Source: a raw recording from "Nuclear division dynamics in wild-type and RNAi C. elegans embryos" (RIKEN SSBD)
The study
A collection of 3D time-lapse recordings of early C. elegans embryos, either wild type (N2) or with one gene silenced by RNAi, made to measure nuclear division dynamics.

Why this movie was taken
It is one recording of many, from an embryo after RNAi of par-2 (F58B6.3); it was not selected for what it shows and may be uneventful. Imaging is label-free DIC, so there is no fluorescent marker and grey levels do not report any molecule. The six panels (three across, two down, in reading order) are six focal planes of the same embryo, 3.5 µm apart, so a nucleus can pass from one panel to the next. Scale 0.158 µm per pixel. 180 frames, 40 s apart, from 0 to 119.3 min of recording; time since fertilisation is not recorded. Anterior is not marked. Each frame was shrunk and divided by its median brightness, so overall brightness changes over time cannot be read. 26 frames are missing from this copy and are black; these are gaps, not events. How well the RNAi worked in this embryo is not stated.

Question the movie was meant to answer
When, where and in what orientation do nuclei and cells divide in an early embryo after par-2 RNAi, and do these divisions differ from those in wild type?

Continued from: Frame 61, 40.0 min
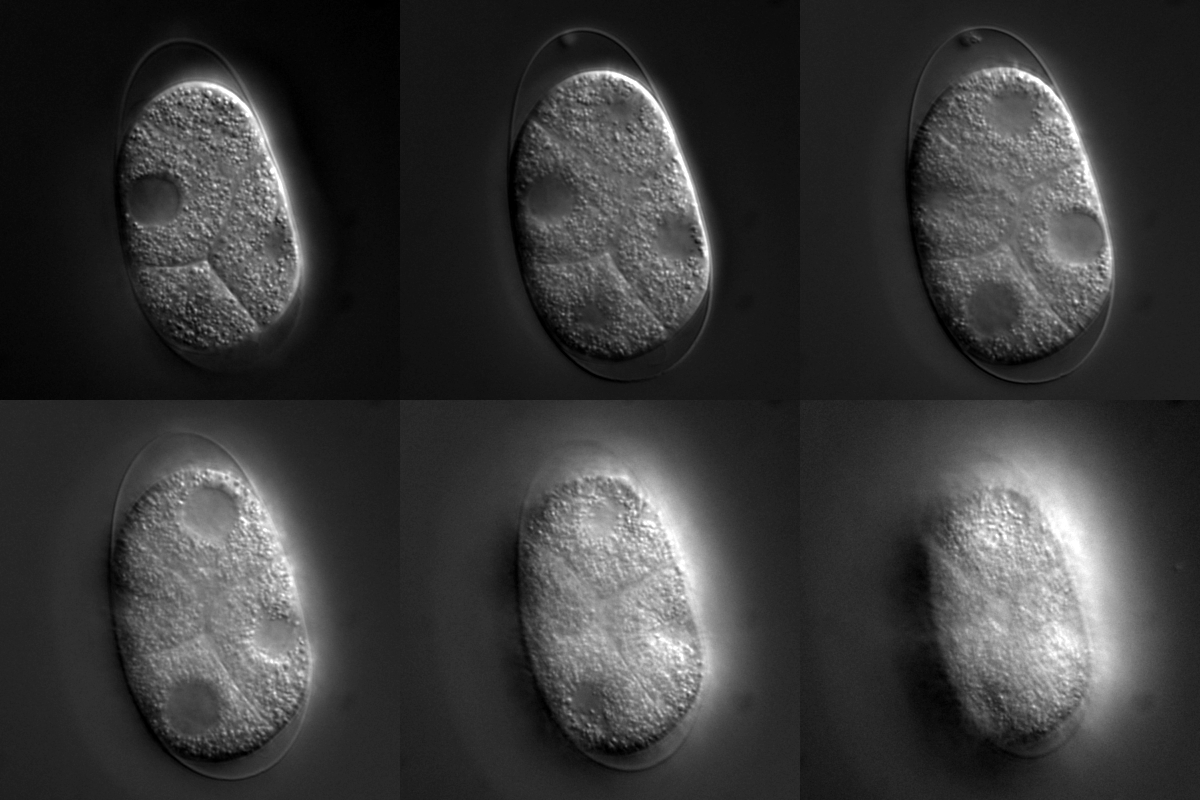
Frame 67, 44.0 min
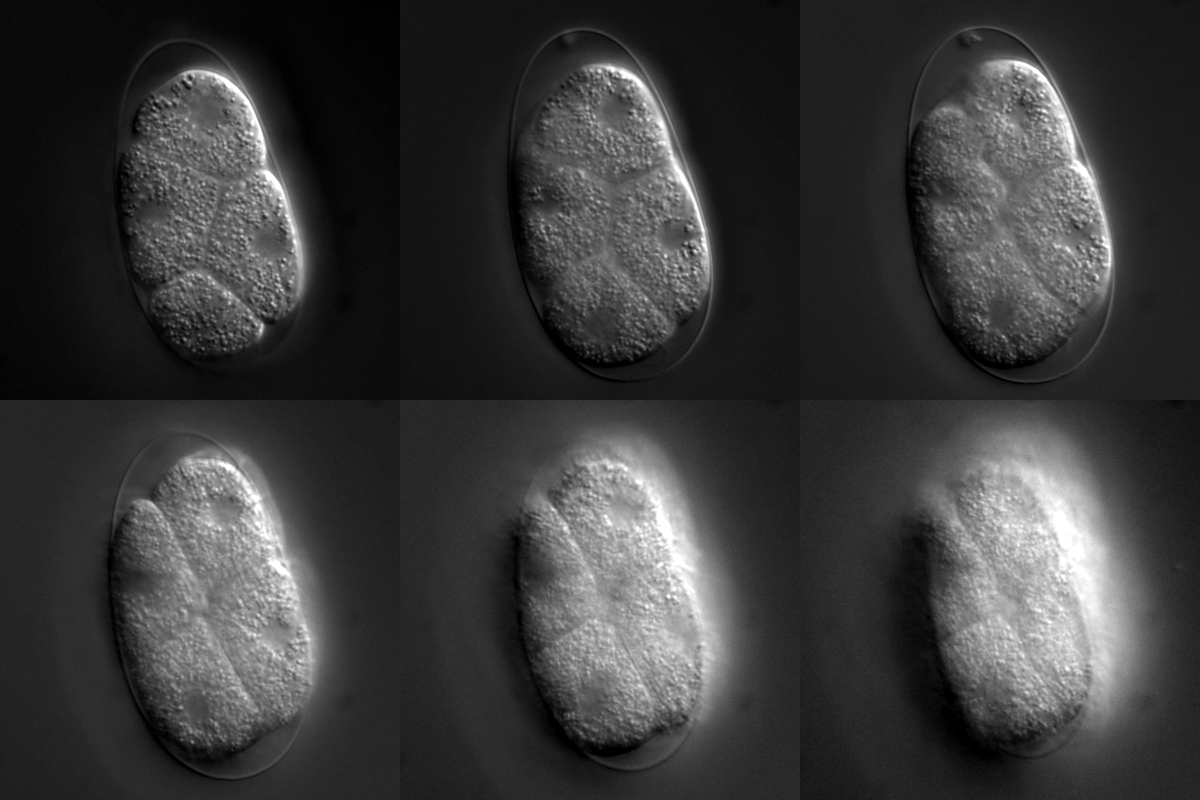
All four cells have entered mitosis within about one minute of each other, so the near-synchrony now carries into a second round. All nuclei stay distinct through 41.3 min. The two anterior sisters lose contrast together over 42.0–42.7 min, and the posterior pair follows within about 40 s, its polar nucleus keeping a faint disc at 42.7 min. Their envelopes are probably breaking down, letting cytoplasm mix in while granule-poor spindle regions replace the discs. In wild type, EMS lags the AB daughters and P2 lags further; in one wild-type embryo of the same collection the polar nucleus outlasts the first anterior one by about 6 min. This compressed order fits par-2 loss, probably because cell-cycle regulators were shared more equally.

By 44.0 min chromosome segregation is under way: several cells hold two well-separated clear zones, and those of the anterior cell lie one above the other in shallow and deep planes, so its spindle points through depth. The cells round up, opening clefts at their existing junctions as the four membranes become prominent. Mitotic cortical tension probably outcompetes adhesion, reversing the interphase packing. Spindles pointing through depth would have furrows nearly face-on, so the start of cytokinesis cannot be judged.

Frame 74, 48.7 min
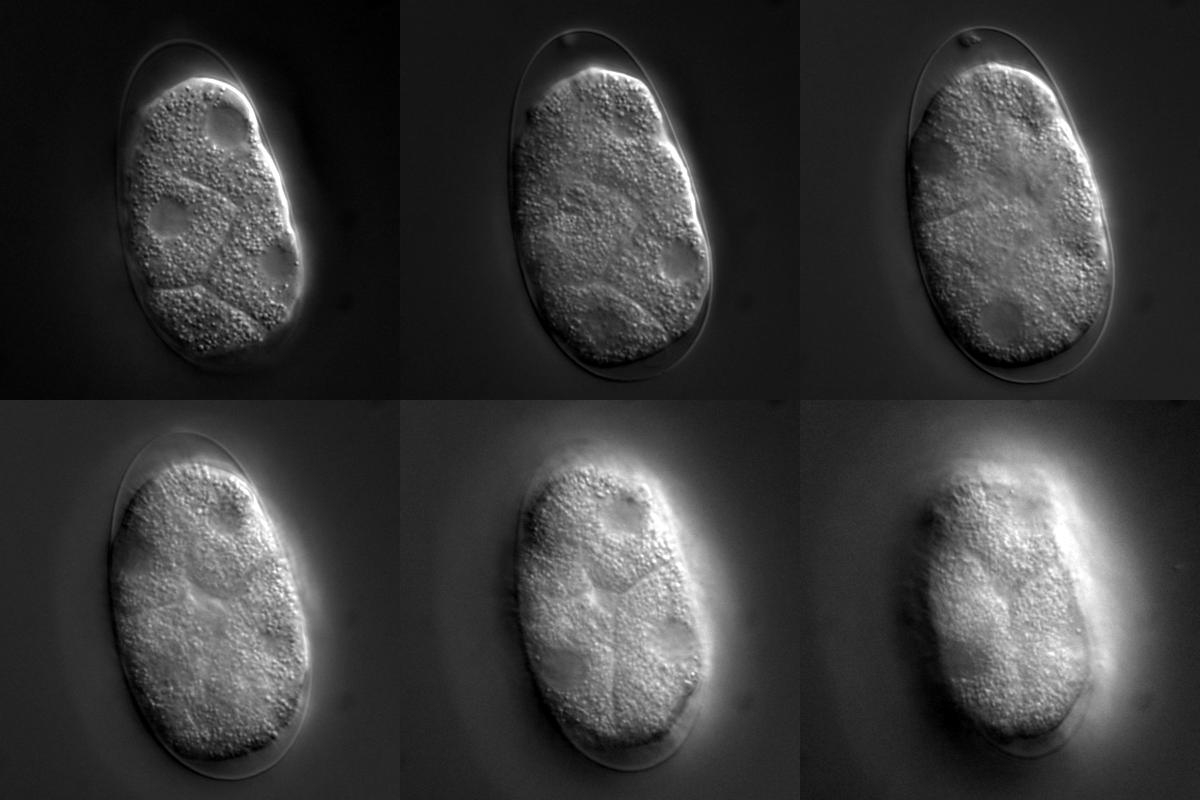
The embryo has completed its third round of mitosis, and eight interphase nuclei can be traced through the planes. The paired clear zones become rounder and sharper from 45.3 min and are smooth, roughly 6–7 µm nuclei by 48.7 min, probably as envelopes import protein. No cell clearly lags, so near-synchrony persists.

The likeliest sister pairs put the anterior and one flank spindle almost straight through depth; the other flank and polar spindles are oblique. None lies mainly along the long axis, whereas wild-type EMS does, under signals from P2. Probably those signals or the cell's response have changed, fitting par-2 loss, though packing could contribute.

With divisions this deep, the new membranes lie nearly face-on, so cytokinesis is mostly inferred. The deep boundaries sharpening by 46.7 min may be old contacts being remodelled. The outer clefts flatten by 48.7 min as the cells re-adhere.

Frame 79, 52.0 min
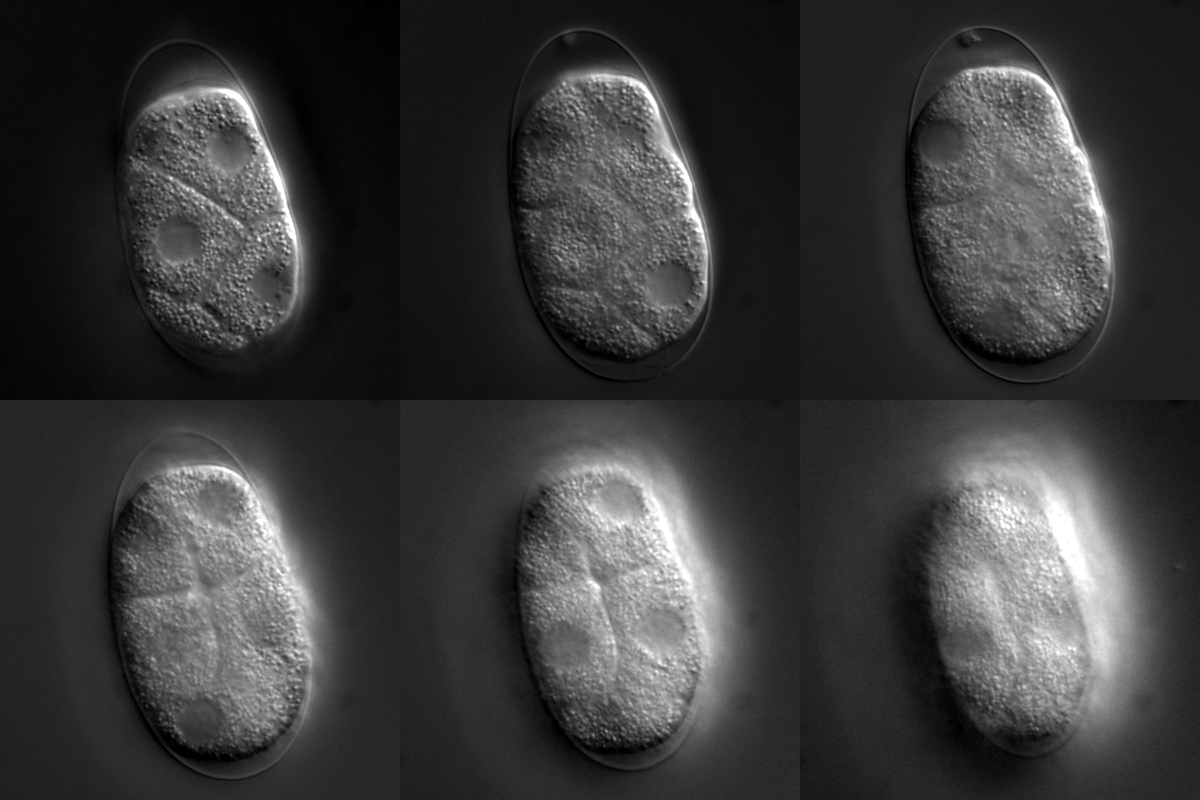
The eight cells stay in interphase while the whole cluster turns inside the eggshell. The three shallowest nuclei move about 3–4 µm posteriorly, the three deep ones roughly 1.5–3 µm anteriorly. The polar nucleus sinks one to two planes, mostly after 50.7 min, and the mid-depth flank nucleus moves forward and somewhat shallower. These linked movements describe a partial pitching turn. The eggshell outline stays fixed in each plane, so refocusing does not explain it. Probably uneven cortical tension and adhesion drive the turn as the rounded cells repack, but the motor is not visible.

The boundaries also become clearer. By 52.0 min a membrane separates the flank cell from the deep anterior cell, completing a four-way junction in the deep planes, perhaps because the turn brings it edge-on. The cells there are therefore separate, though the sister boundaries remain unproven.

The nuclei are smooth and round, with no sign of mitosis. Since position now reflects rotation, the next spindle orientations should be judged against neighbouring cells; the turn itself says little about par-2.

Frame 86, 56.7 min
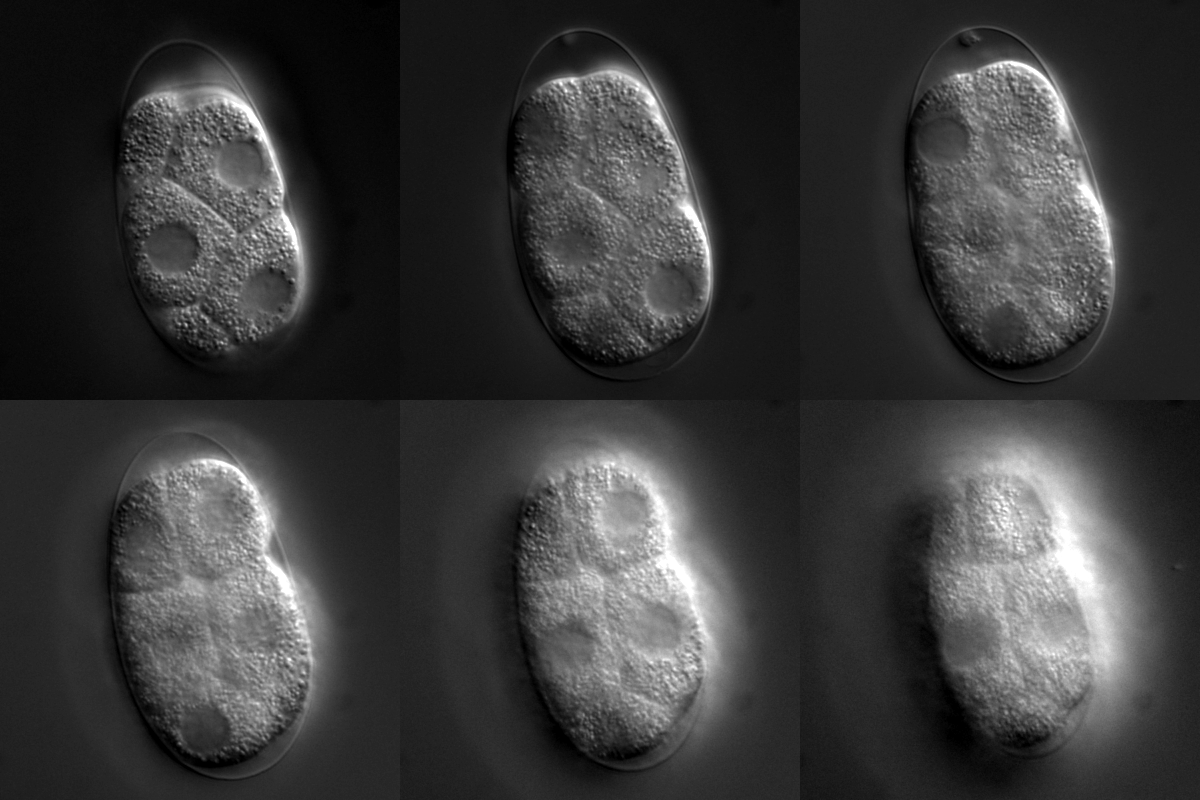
The eight cells remain in interphase, but their nuclei are swelling and the cells are rounding apart, probably approaching the next mitosis. The shallow flank nucleus grows from about 7 to 7.5 µm wide and reaches into the second plane by 54.7 min; the left anterior nucleus swells by roughly 1 µm. Continued protein import, with chromatin expanding as DNA replicates, would explain this. Outlines stay crisp, so no envelope has visibly broken down.

By 54.7 min the anterior surface is notched and a longitudinal membrane separates the left anterior cell from its right-hand neighbour, visible in both deep and shallow planes by 56.7 min. The flank cleft behind the right anterior cells deepens too. Rising cortical tension is probably pulling cells round against adhesion.

The pitching turn has largely stopped: shallow and deep anterior nuclei now both drift about 2 µm posteriorly, rather than in opposite directions. No cell leads yet. Wild-type AB descendants would divide before MS, E, C and P3, so joint entry would extend the synchrony.

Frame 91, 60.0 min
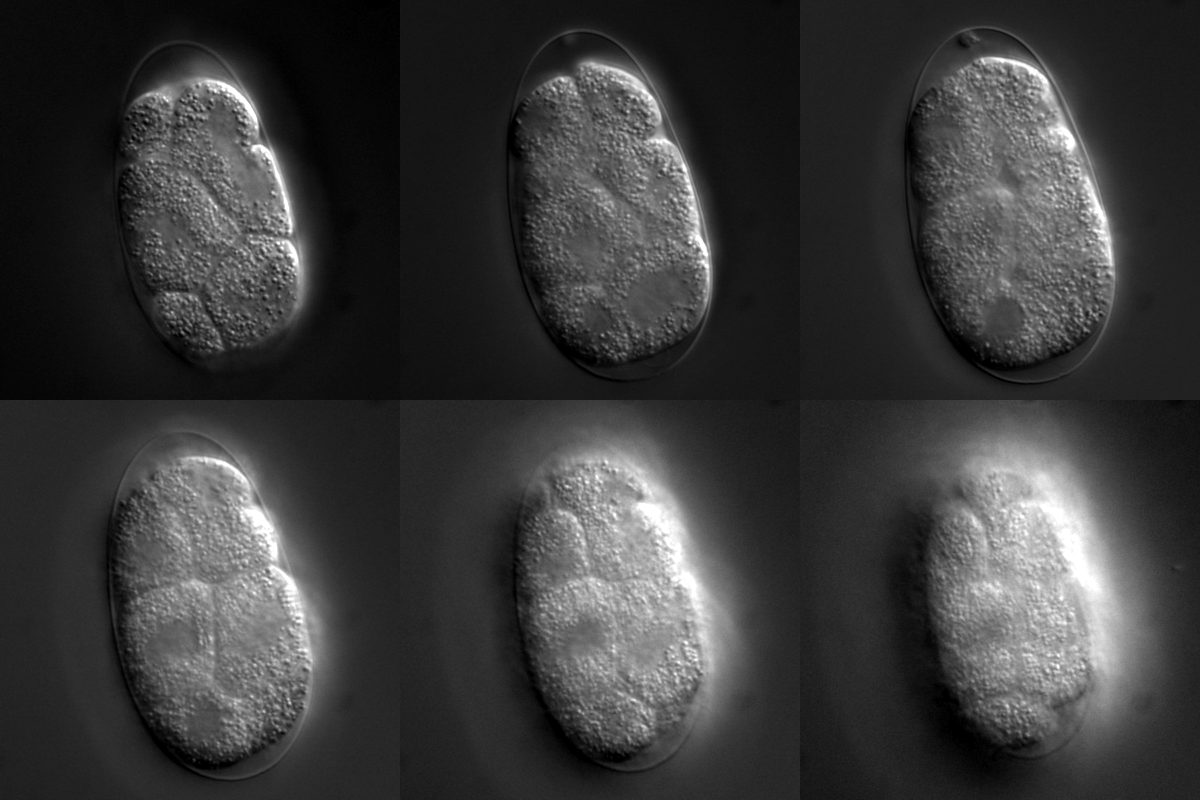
The embryo enters its fourth round of mitosis, starting with the right anterior cells and reaching the polar cell last. The shallow and deep right anterior nuclei blur at about 58.0 min and are gone by 59.3 min. The shallow mid-flank nucleus shrinks, then disappears by 59.3 min. The left anterior nucleus follows only by 60.0 min, when the posterior right and deep middle nuclei are ragged or diffuse, probably as their envelopes break down. The polar nucleus still keeps a crisp disc.

The shallow right anterior cell is already in cytokinesis: at 60.0 min a furrow, absent 40 s earlier, cuts its outer surface between two clear zones lying roughly along the long axis. Clefts beside the deep anterior cells also sharpen, but could be furrows or mitotic rounding.

The polar cell's lag of about two minutes weakens the expectation of joint entry. Residual anterior–posterior differences in cell-cycle regulators, perhaps from partial knockdown, could explain it; differences in cell size could contribute. Cell identities remain uncertain after the turn.

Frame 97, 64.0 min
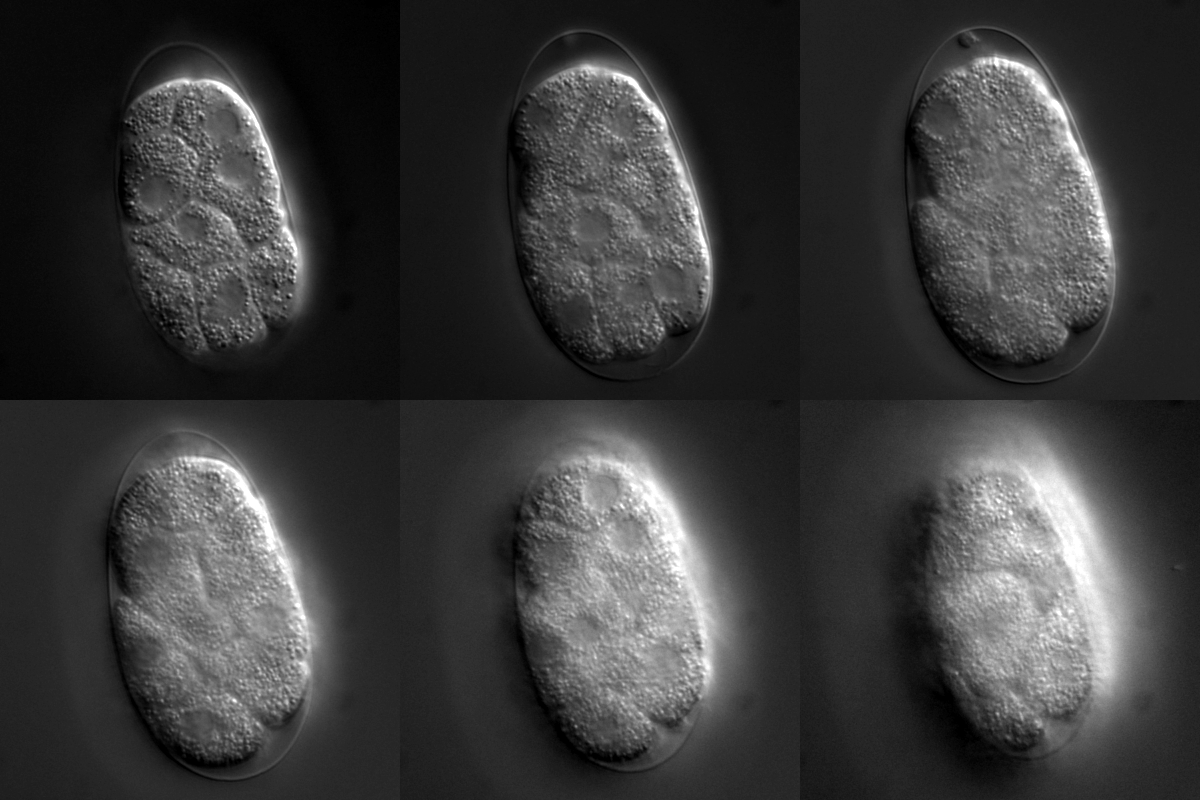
The embryo has largely completed its fourth mitotic round and is rebuilding interphase nuclei. At 64.0 min roughly 14 can be traced, close to the 16 expected if every cell divided; missing frames and face-on boundaries leave a few unresolved.

The right anterior furrow leads to two cells in line along the flank, each with a clear nucleus, confirming a division roughly along the long axis. By 62.6 min a curved membrane separates probable daughters of the shallow mid-flank cell, and a new cleft isolates a right posterior cell from its probable polar-side sister. The polar cell's disc has already given way to a broad, ill-defined clear zone by 60.6 min, probably its spindle region. Nuclei then appear above and below its old depth, so it probably divided through depth.

The polar lag is therefore only about 2 min. Wild-type posterior lineages are usually more staggered, so this still favours weakened cell-cycle asymmetry. Anterior clefts flatten as daughters probably lose cortical tension and re-adhere, while the right posterior cleft persists, consistent with later division there.

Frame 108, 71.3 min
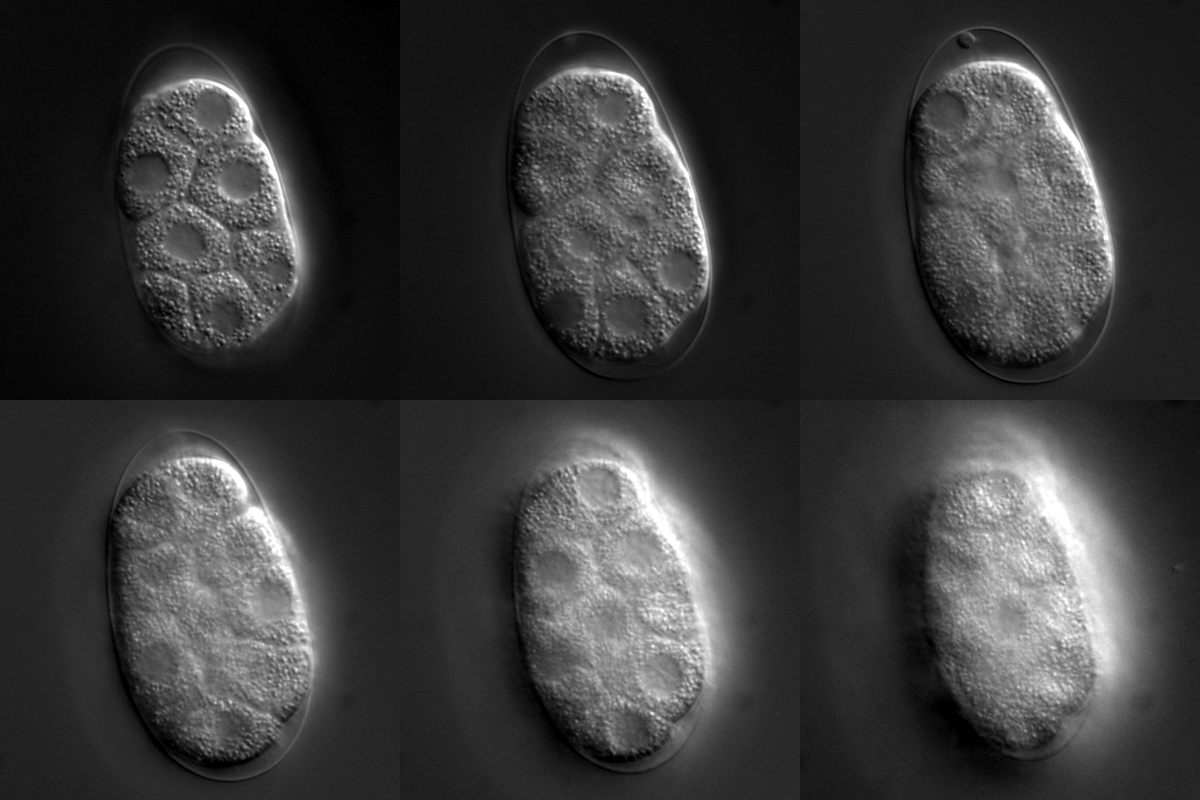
The embryo is in a shared interphase after its fourth mitotic round, rebuilding and enlarging nuclei while its cells first press together, then begin rounding. By 71.3 min about 16 nuclei can be followed through depth, supporting division of all eight cells, though some pairings remain uncertain. The faint nuclei of 64.0 min become crisp discs about 6 µm wide, probably through protein import and chromatin decondensation, with DNA replication contributing.

The right posterior cleft shrinks over the first few minutes, so those daughters probably lose mitotic cortical tension and re-adhere, like the anterior cells before them. From about 68 min a new cleft deepens at the right anterior flank, between the probable sisters of the earlier longitudinal division. With their nuclei still intact, it is not cytokinesis; rising tension before the next mitosis is likely, as in the previous interphase, although simple repacking could also open it.

No nucleus visibly breaks down and no posterior cell remains in mitosis. Shared interphase fits the earlier near-synchrony, but the next order of entry tests it better.

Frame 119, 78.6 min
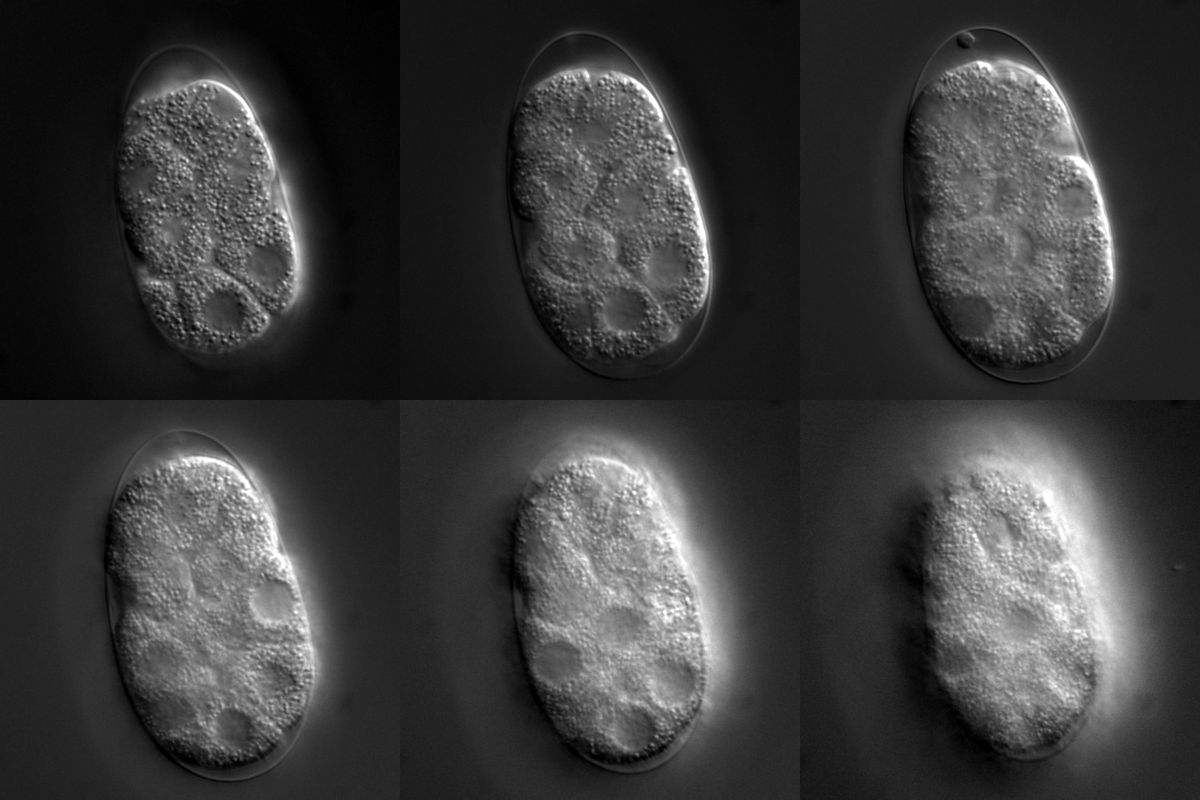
The embryo is entering its fifth round of mitosis, and the anterior half has clearly gone ahead of the posterior. All nuclei stay intact through 76.0 min. The left anterior nucleus has faded by 77.3 min, and by 78.6 min the anterior nuclei have lost their discs in both shallow and deep planes, probably through envelope breakdown. One deep anterior cell shows an elongated clear zone, perhaps its spindle region. The central shallow nucleus has shrunk to a faint patch, while about eight posterior and mid-flank nuclei remain crisp.

This split resembles wild-type timing, where AB descendants precede most P1 descendants. It weakens the case for full equalisation: residual cell-cycle asymmetry, perhaps from partial knockdown, could accumulate over cycles. Lineages are unproven after the turn.

The right anterior cleft flattens as another opens farther back beside a cell whose nucleus is intact, so it is more likely rounding or furrowing of its mitotic neighbour. Meanwhile, the left posterior nucleus sinks about one plane, probably through repacking.

